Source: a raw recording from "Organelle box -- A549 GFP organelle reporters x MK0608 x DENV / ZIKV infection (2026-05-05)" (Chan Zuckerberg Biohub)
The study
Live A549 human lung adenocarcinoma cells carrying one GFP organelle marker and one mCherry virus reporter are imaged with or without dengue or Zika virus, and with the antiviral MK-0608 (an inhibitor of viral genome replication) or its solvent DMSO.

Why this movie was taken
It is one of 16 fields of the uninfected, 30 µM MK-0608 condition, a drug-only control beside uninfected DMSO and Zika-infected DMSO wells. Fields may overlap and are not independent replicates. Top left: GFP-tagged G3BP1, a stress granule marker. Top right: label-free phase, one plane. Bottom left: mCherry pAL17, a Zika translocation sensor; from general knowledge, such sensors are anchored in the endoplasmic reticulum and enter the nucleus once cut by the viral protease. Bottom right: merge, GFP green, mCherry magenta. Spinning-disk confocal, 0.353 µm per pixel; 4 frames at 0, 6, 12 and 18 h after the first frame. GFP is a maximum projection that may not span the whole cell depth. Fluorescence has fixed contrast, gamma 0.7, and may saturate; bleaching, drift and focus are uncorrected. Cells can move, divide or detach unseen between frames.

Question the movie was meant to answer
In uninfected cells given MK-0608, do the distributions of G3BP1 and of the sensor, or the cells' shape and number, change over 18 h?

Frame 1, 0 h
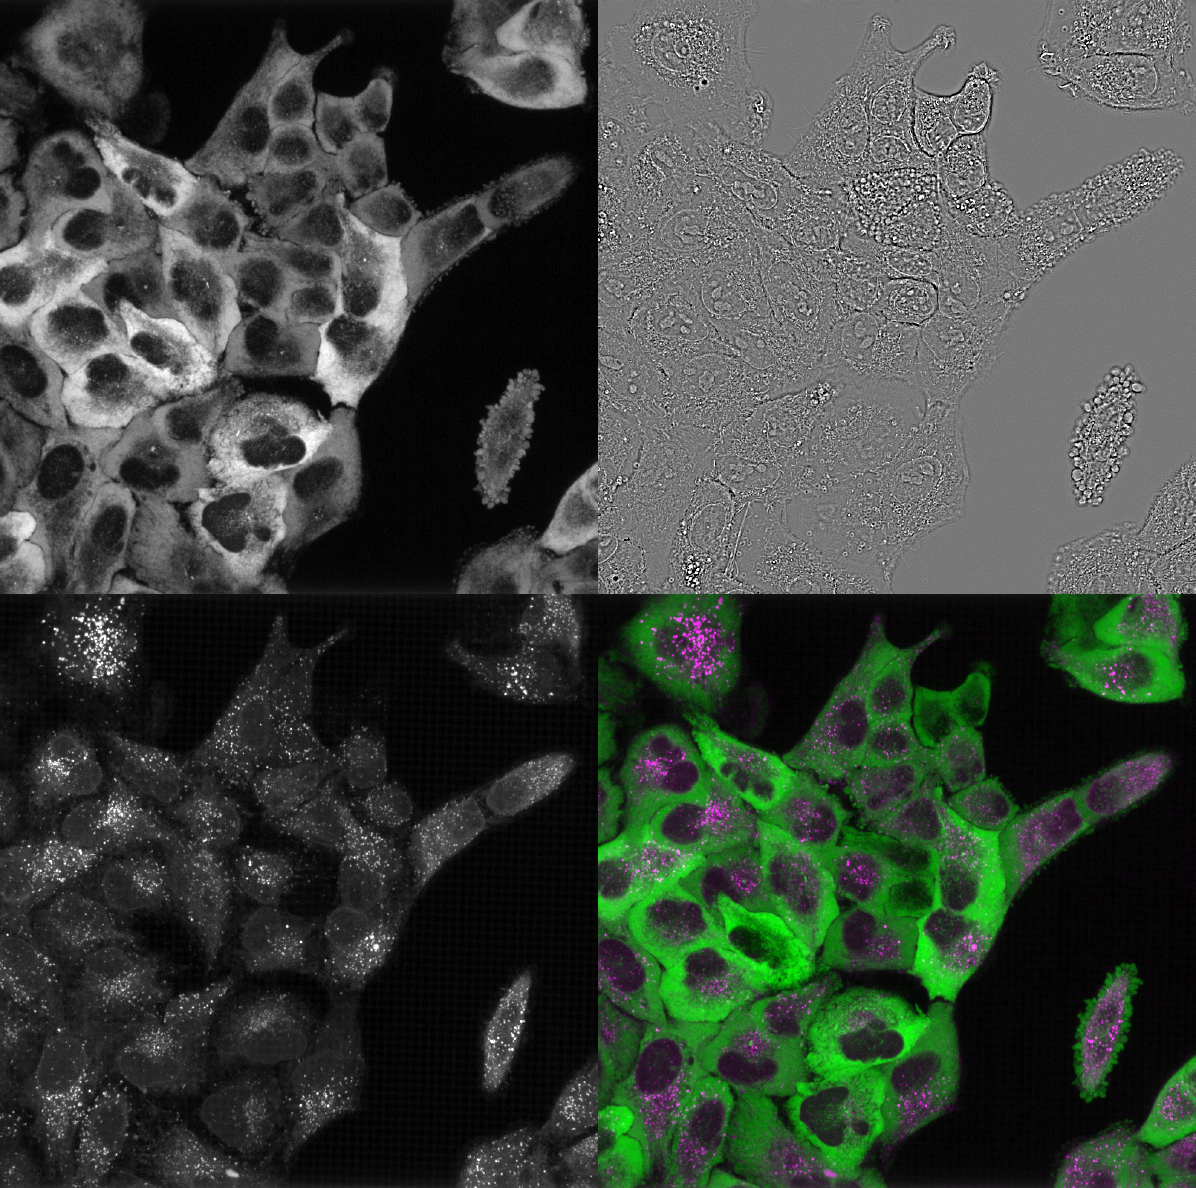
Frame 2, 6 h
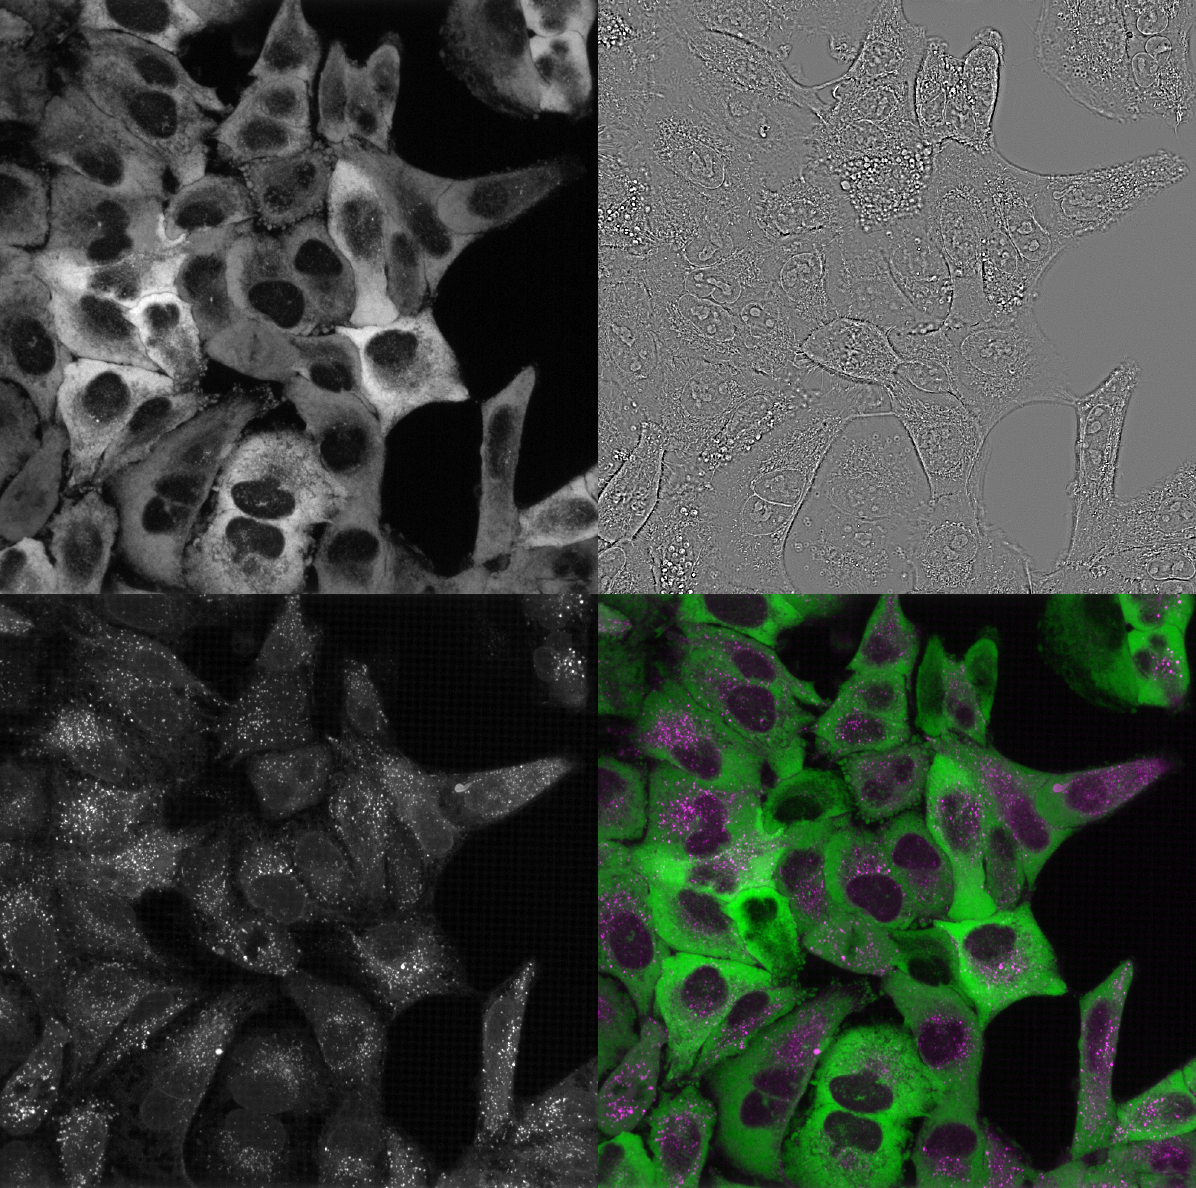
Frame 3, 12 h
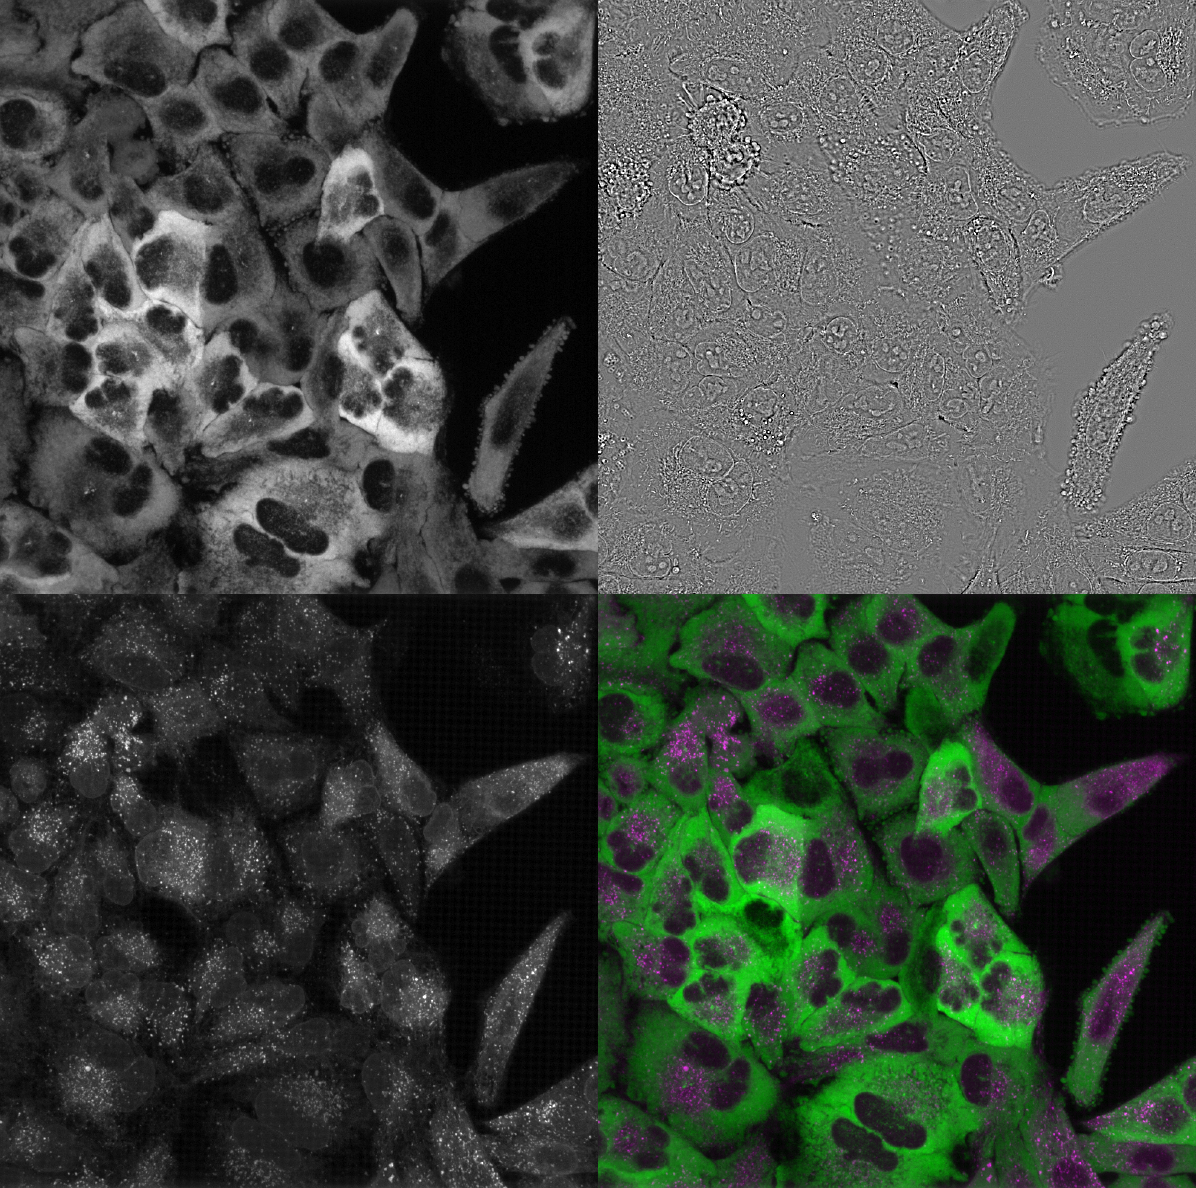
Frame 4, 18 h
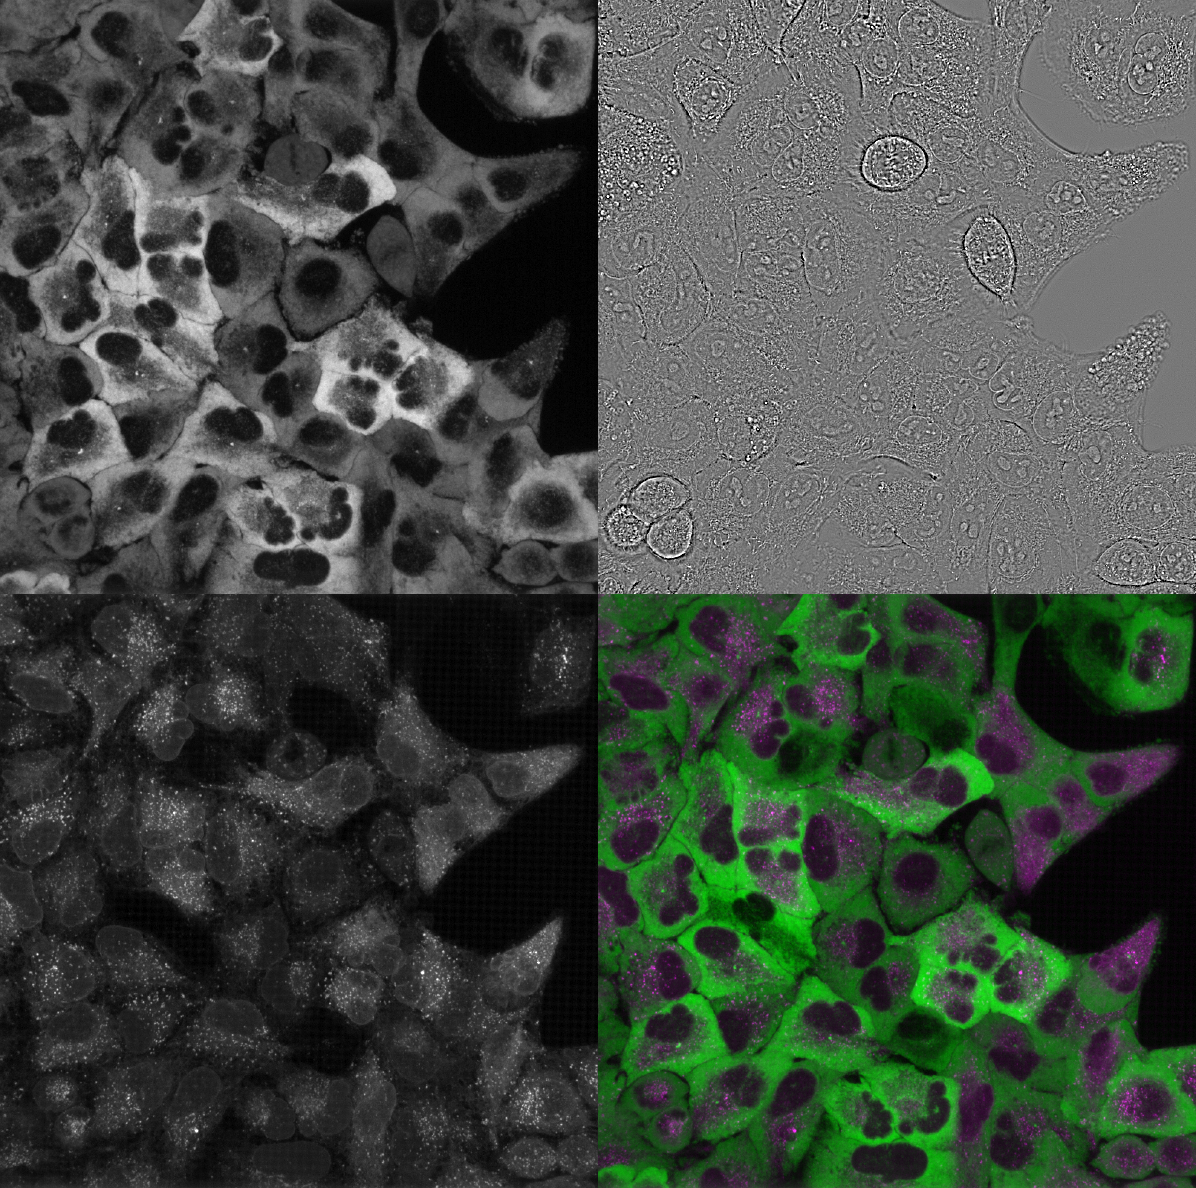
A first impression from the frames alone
Three edge cells replace one within 6 h and keep their lobed nuclei turned toward a shared centre. Seen: at 6 h one strongly G3BP1-positive cell with one rounded nucleus sits at the free edge. At 12 h about three similarly strong cells fill its place, with deeply lobed nuclei crowded near the meeting point of the three cells. The arrangement persists at 18 h. Established: one normal division gives two cells, and two rounds within 6 h would be too fast. Inference: a tripolar division is a candidate, because three daughters would inherit the same reporter level and start with nuclei arranged radially. An ordinary division plus an incoming neighbour would also fit. The trio's persistence at 18 h means that, if it was tripolar, the furrows had not regressed by then.

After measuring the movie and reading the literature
Cell trio more likely from two ordinary divisions
Three bright cells fill the place of one bright cell six hours earlier, but a second bright neighbour became much smaller over the same interval, so two neighbours each dividing in two is somewhat more likely than one cell splitting into three, and the movie cannot settle it.

The lineage is untested: frames six hours apart show no mitosis here, and there is no DNA label or z-stack. What follows concerns one event.

At 6 h a bright G3BP1-GFP cell at the sheet's edge has one large smooth nucleus in all three channels. At 12 h three bright cells meet at a point, with lobed nuclei crowded towards it, and they remain at 18 h. This part of the observation is real.

The first description omits a second bright cell that rested against the first from above. At 12 h its place holds a smaller bright cell with a small two-lobed nucleus, and the top member of the trio overlaps and adjoins its former lower end. Two bright cells became four, so two ordinary divisions can account for the picture. I give this about 55%.

The strongest support is the neighbour's shrinkage: to 0.61 of its GFP and 0.59 of its area. None of 19 comparison intervals in cells without visible division fell that far; the lowest was 0.73. Its nuclear area fell from 1594 to 533 pixels, close to two trio members. The four cells together hold 1.11 times the GFP of the two.

Several measurements go against this reading or weaken it. The trio holds 1.49 times its supposed single mother's GFP, but undivided cells varied from 0.73 to 1.80 over 6 h, and the 1.80 was the mother herself from 0 to 6 h. That excess cannot exclude a three-way division. The shrunken neighbour regained 1.61-fold by 18 h, so projection or hiding may have lowered its 12 h value. The top cell's nucleus faces the trio's centre and not its presumed sister. Its dimmer GFP is weak lineage evidence, because sisters and single cells also vary. Outlines were drawn by hand and the pairing was chosen afterwards. A three-way division keeps about 28%.

The arrangement itself does not discriminate. Lobed nuclei occur in all five other fields opened, both DMSO fields included. In field_G_3_0 two bright cells become three with a similar layout; one apparently divided (daughters/mother 1.18), while its undivided neighbour's nucleus was lobed too. The projection could distort the amounts, but phase and mCherry confirm the nuclei.

Nothing implicates MK-0608. The record has no paper and says nothing on division. Three-way divisions with separate surviving daughters are published in lung cancer HK2 cells (PMC3071733) and MCF10A (PMC13325660). Nothing new remains under the preferred reading. Imaging every few minutes with a DNA dye would settle such cases.

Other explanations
1. Tripolar division of L, with U dividing or shrinking separately: about 0.28. For: three lobed nuclei facing one centre, small nuclear bodies in T, T's nucleus turned away from U's remnant; 2 of 19 comparison intervals reach a ratio above 1.49, so the reporter amount does not exclude it. Against: it leaves U's simultaneous loss of size without its second daughter in view; lobing and small bodies are common in all fields opened.

2. Two-way division of L plus an undivided bright neighbour, including U itself moving down and another cell taking its place: about 0.14. For: in G_3_0 one cell appears to divide beside an undivided bright neighbour whose nucleus is also lobed, giving a similar trio; the lower-edge group in the main movie also looks like one division beside a neighbour. So lobing does not show that all three members had just divided. Against: only U was a bright neighbour touching L at 6 h, and T has 0.65 of U's GFP.

3. Hidden cell or second nucleus in L, or two rapid rounds: about 0.03. One nuclear outline in three channels argues against the first; two rounds in 6 h are implausible (established knowledge).

4. Display or projection artefact as the source of the trio: very unlikely, since phase and mCherry also show the nuclei. The GFP amounts, however, are sensitive to projection.

MK-0608 effect: untested; 1 event.

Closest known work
Nearest: PMC3071733 (passages opened). Chrysotile-treated lung cancer HK2 cells; spinning-disk time-lapse shows tripolar metaphases giving three daughters that stay separate or fuse. Same: lung cancer cells, three daughters. Differs: division filmed, asbestos trigger, not A549.

PMC13325660 (passages opened): spontaneous multipolar mitosis in MCF10A at about 1-2%, tripolar most common, 99.4% survival. Differs: filmed directly, other cell line.

PMC2289843 (passages opened): multipolar mitoses in WiT49, SW480 and HEK293, mostly tripolar or tetrapolar, with unequal segregation.

PMC3382600 (abstract only): multi-daughter division under confinement.
PMC3499576, PMC4750701 (abstracts only): ribonucleoside antivirals and mitochondrial transcription.

Left as new: nothing under the preferred reading; at most one unproven A549 example under the tripolar reading.

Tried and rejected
- My earlier claim that the 1.49-fold trio excess rules against a three-way division: withdrawn. It rested on one non-dividing cell; with 8 cells undivided ratios reach 1.80.
- T's GFP level as lineage evidence: reduced to weak, for the reasons in a check.
- Nuclear lobing or small nuclear bodies as signs of tripolar division: rejected, present in drug and DMSO fields.
- Automatic outline of an isolated spindle cell: failed in frame 2, not used.
- mCherry/GFP ratio for lineage: not discriminating.
- Lower-edge trio in the main movie as a second tripolar case: rejected, two abutting cells at 12 h.
- Some control outlines (giant and binucleate cell) follow cell edges only coarsely.
- Not tested: z-stack, DNA, field overlap, Zika wells.

